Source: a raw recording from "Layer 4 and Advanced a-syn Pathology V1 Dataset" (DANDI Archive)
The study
Alpha-synuclein preformed fibrils, which seed Lewy-like aggregates, were injected into mouse primary visual cortex (V1). Neuronal calcium was then imaged in vivo, in layer 4 at 3-6 months and in other mice at an advanced stage.

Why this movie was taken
It is one of many recordings in the collection, not chosen for its content, and may be uneventful. It is a spontaneous activity run in live Scnn1a-Cre:GCaMP8s mouse 1160, 3 months after injection; whether this mouse got fibrils or was a control is not stated. Two-photon imaging shows GCaMP8s, targeted mainly to layer 4 excitatory neurons, which brightens when they fire; aggregates are not labelled. Left: fluorescence, fixed contrast. Right: same field, rise above each pixel's 30th percentile in this clip (dF/F), black 0% to white +75%; fine speckle is noise and embossed edges are tissue motion. The clip is a 59.6 s excerpt of a longer run (10 raw frames per second, 4 averaged per shown frame, about 0.4 s apart; 150 frames), rigidly aligned and smoothed. Bleaching is uncorrected. Scale is not recorded; the view may be rotated or mirrored.

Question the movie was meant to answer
Without a stated visual stimulus, which cells, if any, change in brightness, when and where, and are any changes shared between cells?

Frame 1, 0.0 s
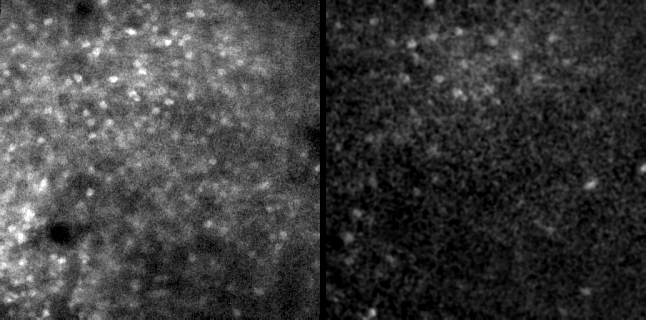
Layer 4 excitatory neurons of mouse V1 fill this field as small, densely packed somata, set in a diffuse glow from GCaMP8s in their dendrites, axons and out-of-focus neighbours. Rounded dark gaps are probably blood vessels, which carry no indicator. These cells normally receive thalamic visual input and amplify it through recurrent excitation before passing it to the superficial layers. When they spike, calcium enters through voltage-gated channels and binds GCaMP8s; the signal rises fast but decays more slowly, so each 0.4 s frame reports recent firing rather than single spikes. Resting brightness also reflects expression and depth, so the dF/F view is the better guide to activity.

Without a stated stimulus, the run probes ongoing activity, which in awake cortex typically follows recurrent input and arousal. Alpha-synuclein aggregates could alter it, but this mouse's treatment is unknown and one clip cannot test that.

At this moment, activity is sparse and modest. A loose group of somata in the densely labelled region sits above baseline, amid a faint haze of raised neuropil signal that suggests some shared local input. A few isolated cells, including one in the sparsely labelled tissue, are also elevated, while most neurons are near baseline. Whether these cells are rising or decaying cannot yet be told.

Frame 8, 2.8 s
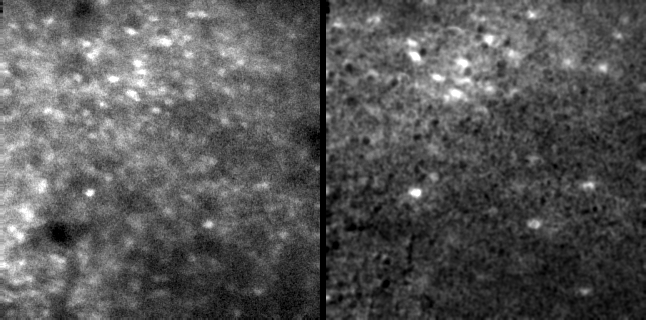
Layer 4 neurons in the densely labelled region are now recruited as a loose local group. Five or six somata that were only slightly elevated climb over about two seconds to become the brightest in the dF/F view, so the earlier group was rising, not decaying. Such a gradual, staggered build-up suggests repeated spiking outpacing GCaMP8s decay, probably driven by shared thalamic or recurrent input, while most of their neighbours stay much dimmer.

A solitary neuron near the large vessel behaves differently: it flares at 0.8 s, falls substantially by 1.6 s and brightens again now, consistent with two separate bursts. Another cell in the sparsely labelled tissue rises only from about 2.4 s.

The neuropil over the dense region also brightens in the last two frames, as tissue motion smears the cells and embosses their edges. The mouse probably moved, so an arousal-linked wave of input is plausible, but a focal shift could contribute to this late, diffuse rise; the group's climb began before it.

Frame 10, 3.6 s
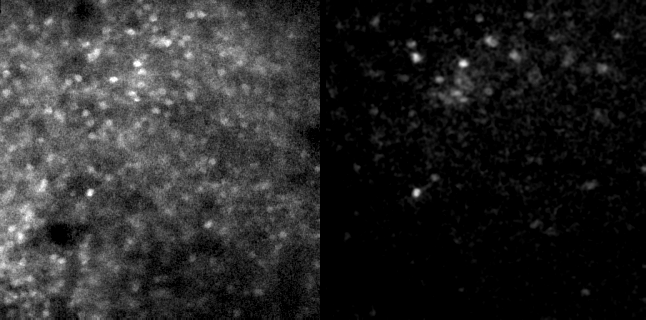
The layer 4 group keeps firing while the diffuse glow around it collapses. Measured against their immediate surroundings, most of the recruited somata ease only slightly over 0.8 s. The apparent general dimming is mostly the loss of haze beneath them, so it is not evidence that the burst has ended. Two or three somata in the dense region and the solitary neuron near the large vessel stay well above baseline, so these cells probably keep spiking. The lower cluster is the exception: its brightest soma has been declining since about 1.2 s and now leaves only a patchy glow, as expected if its firing slows and calcium is cleared faster than new spikes refill it. A small neighbour of the solitary neuron brightens briefly at 3.2 s, then dims. The active cells in the sparse tissue are weaker but have not gone.

The field brightness falls by about a fifth across the whole field in two frames. Resting somata regain their sharpness by 3.2 s as motion settles, yet the larger part of the fall comes after that, so refocusing alone does not explain it. A shared fall in neuropil signal is plausible; in mouse V1, neuropil fluctuations are coherent over at least 200 µm (PMC5519560).

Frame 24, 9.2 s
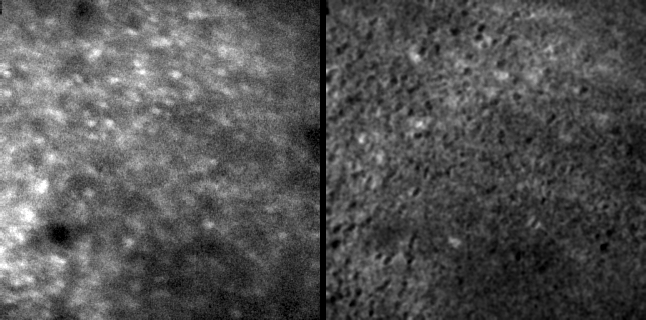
Layer 4 activity passes from one small set of neurons to another rather than ending with the first burst. The solitary neuron near the large vessel fades to near baseline by about 6.4 s. GCaMP8s itself decays in a fraction of a second (half-decay about 0.2 s in fly visual neurons, PMC10060165), so this slow fade probably means its firing tapered off. Two somata in the dense region stay bright through 8.4 s, far too long for indicator decay alone, so they keep spiking.

Other cells join at different times. One neighbour flares by 4.4 s, dims around 5.6-6.0 s, then recovers by 7.2 s. A second is active from about 4.4-4.8 s and climbs to its peak near 7.2 s; a third builds up from about 5.2 s to a plateau at 7.2-8.4 s. Their peaks overlap but their onsets do not, so the recruitment looks staggered and selective rather than a common volley, and most neighbours never join.

At 9.2 s the field-wide signal jumps as the somata smear and emboss, so the mouse probably moved. Arousal-linked neuropil input may contribute, but motion or defocus prevents reading this as a population burst.

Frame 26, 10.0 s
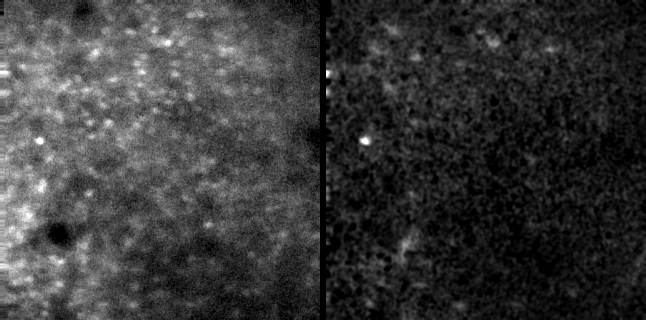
One layer 4 neuron at the margin of the densely labelled region fires a strong burst while its neighbours stay quiet. Only slightly raised at 9.2 s, its soma reaches the top of the dF/F scale by 9.6 s and stays there at 10.0 s. So fast a rise suggests a brief volley of spikes rather than the slow build-up of the first group, and continued spiking probably keeps it bright. The tissue has not yet returned to its resting position: neighbouring somata are still blurred at 10.0 s and the alignment edge is still displaced. A cell carried into the focal plane therefore cannot be ruled out by sharpness alone, but no resting neighbour shows a comparable rise, and the compact soma far exceeds the haze.

The field-wide haze falls in two steps while that blur persists, so refocusing alone does not explain the fall and a fading shared input remains possible. Several cells elevated then are now dim, leaving a few weakly raised somata in the dense region. A diffuse patch near the large vessel also stands out, perhaps active neuropil, but displaced tissue beside the vessel could produce it.

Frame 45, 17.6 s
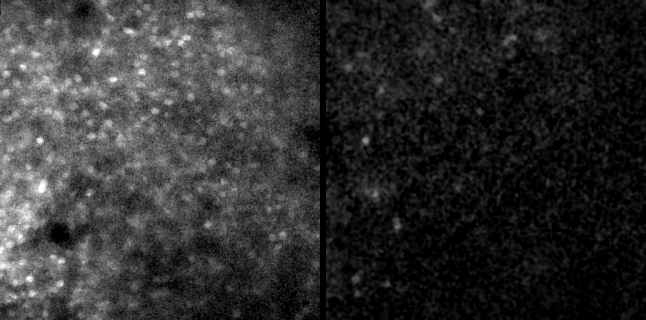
Layer 4 firing stays sparse, with neighbouring neurons bursting at different times. The neuron that burst at 9.6 s stays strongly raised above its surroundings through 11.6 s; it looks dimmer at 11.2 s only because the haze beneath it drops. It falls by 12.0-12.8 s, as firing stops and GCaMP8s releases its calcium. It rises again from about 14.4 s and holds a lower level through 17.6 s, even at 15.2-16.0 s when the surrounding field is darkest. This is a second, weaker bout, too long for indicator decay and so probably sustained by spiking.

A second neuron, between this cell and the large vessel, appears by 10.8 s as the tissue regains focus, is bright through about 13.6 s, and has gone by 14.4 s. At 12.8-13.6 s it sits within a local glow, probably neuropil or out-of-focus neighbours sharing input, though the wider field does not join.

From 16.4 s a compact soma at the vessel margin rises clearly and fades by about 18 s. The field stays sharp and in register, so it is more likely brief firing than displacement. Weak patches in the dense region and a faint haze return with it, and mild shared input is possible.

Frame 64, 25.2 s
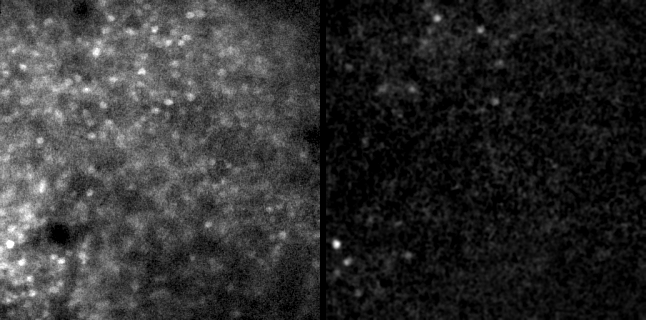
Layer 4 firing passes to a new, scattered set of neurons, with each burst largely on its own schedule. One of two adjacent somata far from the large vessel peaks around 19.6-20.0 s and fades by 22.8 s. That decline takes over two seconds, so its firing probably tapers off rather than stopping at once. A neuron beside the large vessel, quiet at 20.0 s, is bright by 21.6 s and then stays raised through 25.2 s. Measured against its surroundings its level is nearly steady, so the dip and the brighter phase near 24.0 s mostly follow the haze beneath it. Staying up for over three seconds, it probably fires repeatedly. A close neighbour joins by about 24.8 s, perhaps through local recurrent input or by coincidence.

Near the smaller vessel, one soma appears by 21.6 s and another by 22.8 s; both persist, and several weaker cells join by 25.2 s. Such staggered overlap fits loosely shared input better than a synchronous volley.

The field-wide haze flickers, spiking at 21.2 s and nearly vanishing at 18.8 and 22.8 s, without tracking these bursts. Resting somata stay sharp and in register throughout, so focal shift is not supported; a brief, shared neuropil signal is the likelier source, though a change in recording brightness is not excluded.

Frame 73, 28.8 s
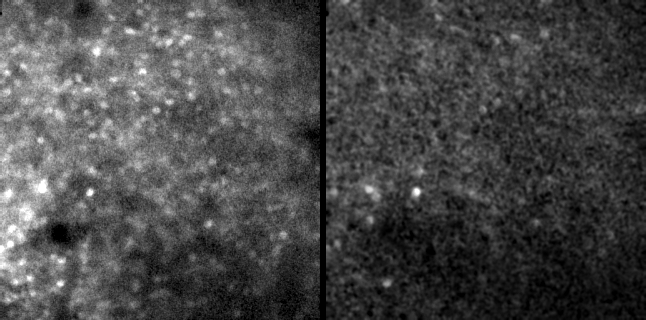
Layer 4 neurons around the large vessel now fire almost together, the clearest shared onset in this stretch. Between 27.6 and 28.0 s, one soma goes from barely raised to about half of full scale and climbs to the top by 28.8 s; it is the same solitary neuron that flared twice in the first seconds. A small, diffuse cluster beside it and a separate cell across the vessel brighten in the same step, and all are elevated at 28.8 s. Such a fast, shared rise suggests a brief common volley, thalamic or recurrent, reaching a few selected cells.

The earlier vessel-side neuron follows a different course, weakening from about 26.4 s but still faintly raised at 28.8 s, so its repeated firing probably tapers off independently of this volley. In the dense region, one soma dims as its immediate neighbour peaks at 27.2-27.6 s and then fades, so even adjacent cells fire at separate times.

The field-wide haze, almost absent at 26.4 s, climbs from 27.2 s, mostly over the dense tissue. Resting somata keep their sharpness and shift by no more than about a pixel, so this looks more like shared neuropil input than defocus. Neither would readily explain the compact, bright vessel-side somata.

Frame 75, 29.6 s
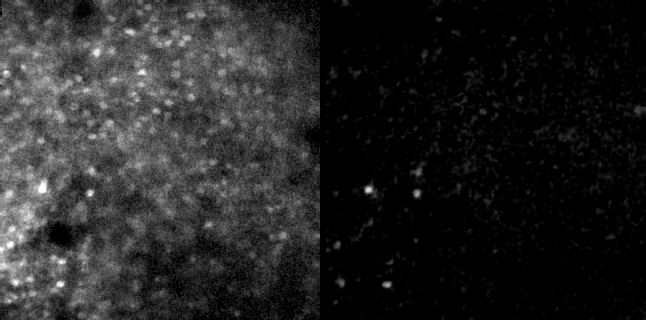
The layer 4 neurons that rose together around the large vessel now diverge, so their shared onset does not become a shared time course. The soma that led the volley looks dimmer by 29.2 s, but measured against its surroundings it declines only slightly, so some firing probably continues. One member of the cluster beside it brightens and is among the strongest cells at 29.6 s, while its companions stay weak. Across the vessel, the soma that joined the volley keeps strengthening above its surroundings through 29.6 s, whereas a fainter neighbour flares at 29.2 s and dims within a frame. These rises occur against a falling background, so they probably reflect renewed spiking, perhaps from local recurrent drive after the common input.

The haze collapses over 0.8 s, leaving most of the field near or below baseline, including the sparsely labelled tissue. Resting somata remain in register and about as sharp as before, so a focal shift is not supported. Fading shared neuropil input is a plausible cause, and losing that glow accounts for much of the active cells' apparent dimming.

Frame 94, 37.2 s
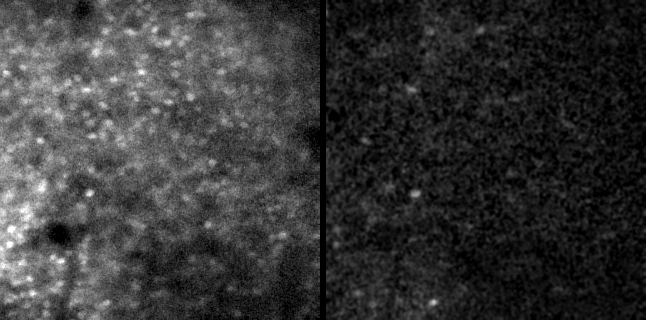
The layer 4 neurons around the large vessel fall nearly silent, then a selected few are recruited together. By 30.8 s the earlier group has almost faded, leaving one soma, the leader of the previous volley, still raised beside the vessel. Between 31.2 and 31.6 s that soma, an adjacent pair and a separate neuron in the tissue beyond the vessel all jump to the top of the dF/F scale in a single step. A brief haze accompanies this onset, but when it collapses at 32.0 s the four somata remain bright against a dark field. Their rise is therefore real firing, perhaps driven by a selective volley of shared thalamic or recurrent input.

Their courses then diverge. One of the pair fades by 33.2-33.6 s, while the vessel-side soma, the separate neuron and, more weakly, the other pair member stay elevated through 36.0 s, too long for GCaMP8s decay alone, so they probably keep spiking. Another cell near the vessel joins only by 34.8 s and then declines. By 37.2 s most are weak, though the separate neuron is still clearly raised.

The field-wide haze rises again at 33.6 and 37.2 s. The alignment edge shifts by only about a pixel and resting somata stay sharp, so motion is weak evidence here and shared neuropil input remains possible.

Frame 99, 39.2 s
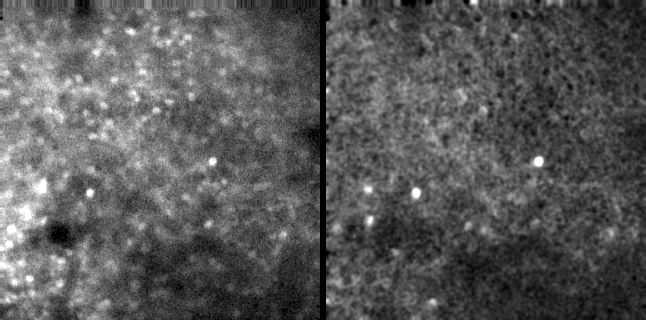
Two layer 4 neurons that jumped together at 31.6 s burst together again. Between 37.2 and 37.6 s the soma near the large vessel and the neuron on its far side both brighten sharply, and a distant neuron rises faintly in the same step, while the background stays steady. Repeated co-activation of the same pair makes shared input more plausible than chance, though two events cannot establish it. The vessel-side soma then sits at the top of the dF/F scale through 39.2 s, probably topped up by continued spiking, though saturation hides its exact course. The far-side neuron declines only slowly and is still clearly raised at 39.2 s.

The distant neuron climbs steeply from 38.4 to 39.2 s, a second and stronger bout. One soma beside the vessel begins rising by 38.8 s and another appears at 39.2 s, so these late onsets may also share input.

At 39.2 s the field-wide haze jumps as the alignment edge shifts by several pixels and tissue embosses, so the mouse probably moved; arousal-linked neuropil input could accompany it. The distant neuron began rising earlier and far exceeds this haze, but the last vessel-side onset is less secure.

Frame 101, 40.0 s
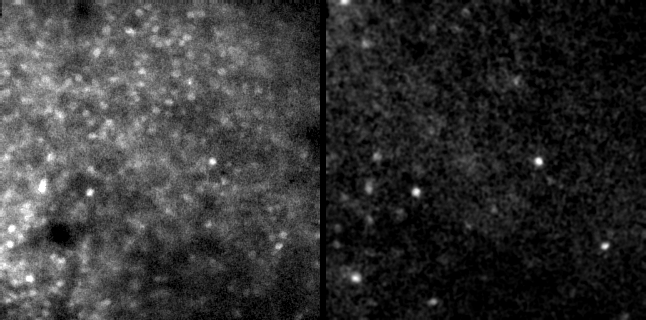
Layer 4 firing again shifts to new cells as the motion-linked haze collapses. Two neurons, the one near the large vessel and the distant one that climbed at 39.2 s, remain bright against an almost dark background at 40.0 s. Their signals therefore reflect real calcium, sustained by further spikes or still decaying, rather than the focal shift.

The two late vessel-side somata dim sharply by 39.6 s, and one is nearly gone by 40.0 s. Brief firing with GCaMP8s decay could explain this, but their fall alongside the haze weakens the earlier suggestion of shared input.

Far from the large vessel, one of two adjacent somata brightens from 39.6 to 40.0 s while its neighbour fades, so the pair does not fire as a unit. Across the vessel, another neuron becomes bright only at 40.0 s. Both rise as the background falls, which favours fresh spiking, though refocusing may add to it.

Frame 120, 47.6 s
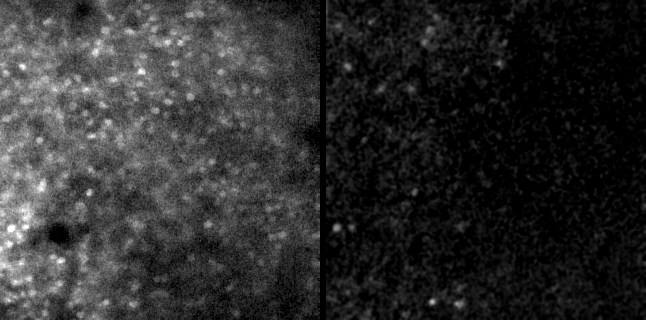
Layer 4 activity contracts to a few neurons, mostly around the large vessel, which fire in small, overlapping groups. Nearly the whole field drops below baseline at 41.2 s. Resting somata stay sharp and in register, so this is a loss of diffuse signal rather than defocus. When the haze partly returns by 42.4 s it does so outside the densely labelled region, which stays dark; such regional structure favours neuropil activity over a uniform change in recording brightness. Two of the earlier bright neurons stay weak, so their firing has probably ended, while the distant neuron remains raised and fades only over the next seconds.

One vessel-side soma is raised from about 40.4 s and holds until 44.8 s. Two other cells, one on each side of the vessel, step up together between 41.2 and 41.6 s and fade by about 44 s. The first soma's immediate neighbour brightens only by 44.0 s and remains raised to 47.6 s, while a third beside them joins at 44.4 s. This staggered order could reflect local recurrent drive. A neuron farther along the vessel-side tissue, nearly silent at 42.4 s, is bright from 44.0 s, then declines slowly, a second, stronger bout; its neighbour joins by 47.6 s.

Several dense-region somata rise weakly from 46.4 s, perhaps a new shared input, though the accompanying haze makes this tentative.

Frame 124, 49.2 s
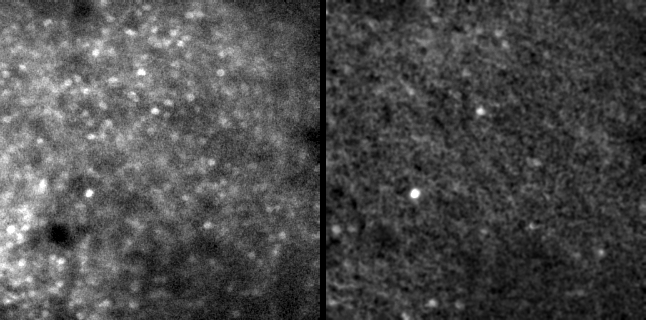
Two widely separated layer 4 neurons now burst in near-synchrony while most others do not join. A soma beside the large vessel, only faintly raised from 47.6 to 48.8 s, reaches the top of the dF/F scale at 49.2 s. A dense-region soma, a weak blur at 48.8 s, brightens sharply in the same step. So fast a rise suggests a volley of spikes in each, and the shared timing could reflect common thalamic or recurrent input, though one coincidence cannot show it. A neuron in the sparse tissue also rises weakly from 48.8 s.

The vessel-side cells active at 47.6 s mostly fade as calcium is cleared. The weak dense-region somata do not build up, weakening the earlier idea of a new shared input there.

The field-wide haze flickers, then jumps at 48.8-49.2 s with smearing and embossing, so the mouse probably moved. Arousal may contribute, but the two compact, bright somata far exceed this haze.

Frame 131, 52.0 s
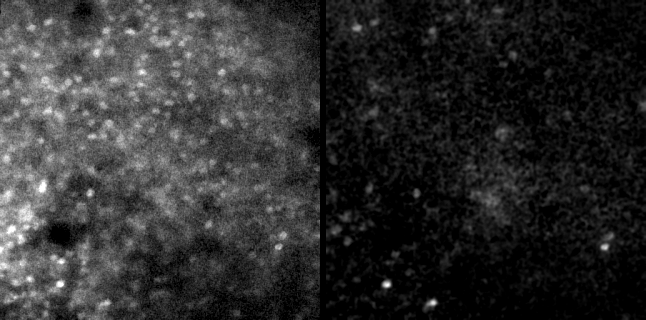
Layer 4 activity broadens into one of the widest joint onsets so far before collapsing. The two neurons that burst at 49.2 s follow separate courses: the vessel-side soma stays near the top of the dF/F scale through 50.4 s, so it probably keeps spiking, then dims from 50.8-51.2 s, while its weaker dense-region partner has gone by 51.2 s.

By 50.0 s, a soma beside the large vessel, the already active neuron farther away on the same side and a dense-region cell brighten together; only the second lasts, still bright at 52.0 s. At 50.8 s about six scattered somata step up in one frame, several of them in the dense region and strong. The field's haze is near its highest then, but resting somata are sharp and in register, so a shared, population-level input is plausible. Alignment-edge disturbance follows only at 51.2 s. Most of this set fades by 52.0 s, whereas a soma across the vessel that appears at 51.2 s stays bright.

As the field-wide haze collapses at 52.0 s, a close pair in the sparse tissue, clear by 51.6 s, persists and one member brightens, favouring fresh spiking. A diffuse patch also remains, perhaps local neuropil or out-of-focus cells.

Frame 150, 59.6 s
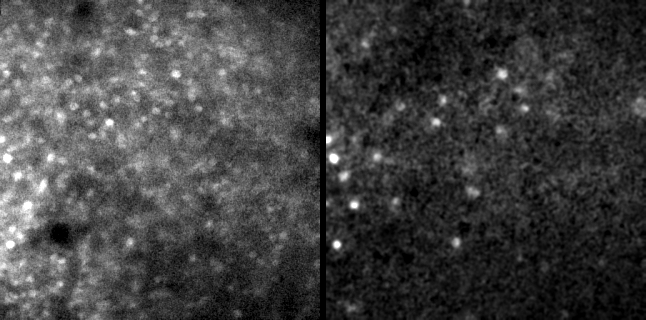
Layer 4 neurons beside the large vessel form the most sustained shared burst so far, and activity then extends into the dense region. Several somata appear by 54.0 s, just after an abrupt tissue movement at 53.2 s. They stand out at 54.4 s while nearly the whole field is below baseline and resting cells are sharp again, so the motion-linked haze cannot account for them; a movement-related or arousal-linked trigger is possible. At least two reach or approach the top of the dF/F scale by 56.0-57.2 s. Others join at 54.8-56.0 s, and most remain raised at 59.6 s. Over five seconds is too long for GCaMP8s decay alone, so shared input or recurrent excitation probably keeps them spiking.

Scattered dense-region somata are only faint at 57.2 s, clear at 58.4 s and brighter at 59.6 s, suggesting progressive recruitment. The haze rises alongside and some resting somata look dimmer, so a slow focal shift may contribute to this later set.

Meanwhile the sparse-tissue pair is nearly gone by 54.4 s. Of two earlier vessel-side cells, one fades over about two seconds and the other holds until about 57 s before declining. Both are slower than the indicator's decay, so their firing probably tapers off.

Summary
Layer 4 excitatory neurons receive thalamic input and excite one another; when they spike, calcium enters and GCaMP8s brightens, then dims within a fraction of a second once firing stops, so bursts lasting seconds imply continued spiking. Over this minute, firing stayed sparse and passed among small, changing subsets while most neurons stayed near baseline. A loose group in the densely labelled region built up to 2.8 s, and several of its cells stayed active to 8 s as others joined. A single marginal neuron burst at 9.6 s and again, more weakly, from 14.4 s. Neurons around the large vessel rose together at 28.0 s and diverged by 29.6 s; four cells jumped together at 31.6 s, and two of them again at 37.6 s. Staggered bursts followed, then two distant neurons rose together at 49.2 s and about six scattered cells at 50.8 s. From 54.0 s several vessel-side somata stayed active for over five seconds, and dense-region cells joined by 58.4-59.6 s. A diffuse haze rose and collapsed repeatedly. Some rises came with tissue motion, but many swings left resting cells sharp and in place, so defocus does not explain them. Shared neuropil signal, which is coherent across mouse V1 in other work (PMC5519560), is plausible.

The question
The movie answers this partly. Scattered somata clearly change, mostly in the dense region and around the large vessel, with a few in the sparse tissue. Isolated bursts are clearest at 9.6-10.0 s and in the distant neuron at 38.8-40.0 s. Shared onsets appear at 28.0, 31.6, 37.6, 49.2 and 50.8 s, and overlapping sustained activity at 54.0-59.6 s; these involve selected cells, and their later courses usually differ. By cell count alone, only the six-cell step at 50.8 s stands out from what independently time-shifted traces give, so the smaller coincidences remain suggestive. The 29.6 and 32.0 s frames show compact somata bright while the field is dark, which refocusing cannot readily explain. The field-wide rises at 2.8, 9.2, 39.2 and 53.2 s coincide with motion and stay unresolved. Cause, behavioural state and any alpha-synuclein effect cannot be read here.

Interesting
1. A few neurons are used repeatedly. The soma above the large vessel fires in the first seconds, at 28, 31.6, 37.6 and 49.2 s, and a neuron beyond the vessel jumps with it at 31.6 and 37.6 s; their traces correlate at about 0.5, more than any time-shifted comparison, while many neighbours never stand out. They may share input or be connected. Recurrence is sure, the cause is not; extract traces from the full run, compare sessions, and stimulate one while recording the other.

2. Adjacent somata often fire in turn rather than together (25-28, 39.6-40.0 and 42-45 s), and among the most active cells correlation was near zero on average and did not rise with proximity. Neighbours may receive different inputs, or inhibition may separate them. Confidence is moderate for the timing, low for mechanism. Test with neuropil-corrected cross-correlations over the whole run, then holographic stimulation of one neighbour.

3. The final vessel-side burst outlasts GCaMP8s decay, follows an abrupt movement at 53.2 s and precedes the dense-region activity. This could be sustained recurrent drive spreading across layer 4, or a change in arousal; in darkness, though, locomotion barely drives V1 excitatory cells, including those in layer 4 (PMC5030095). Confidence is moderate for persistence, low for spread, since focus may have drifted. Test with pupil and running records, multi-plane imaging, and thalamic silencing; comparing fibril and control mice would show whether pathology matters.

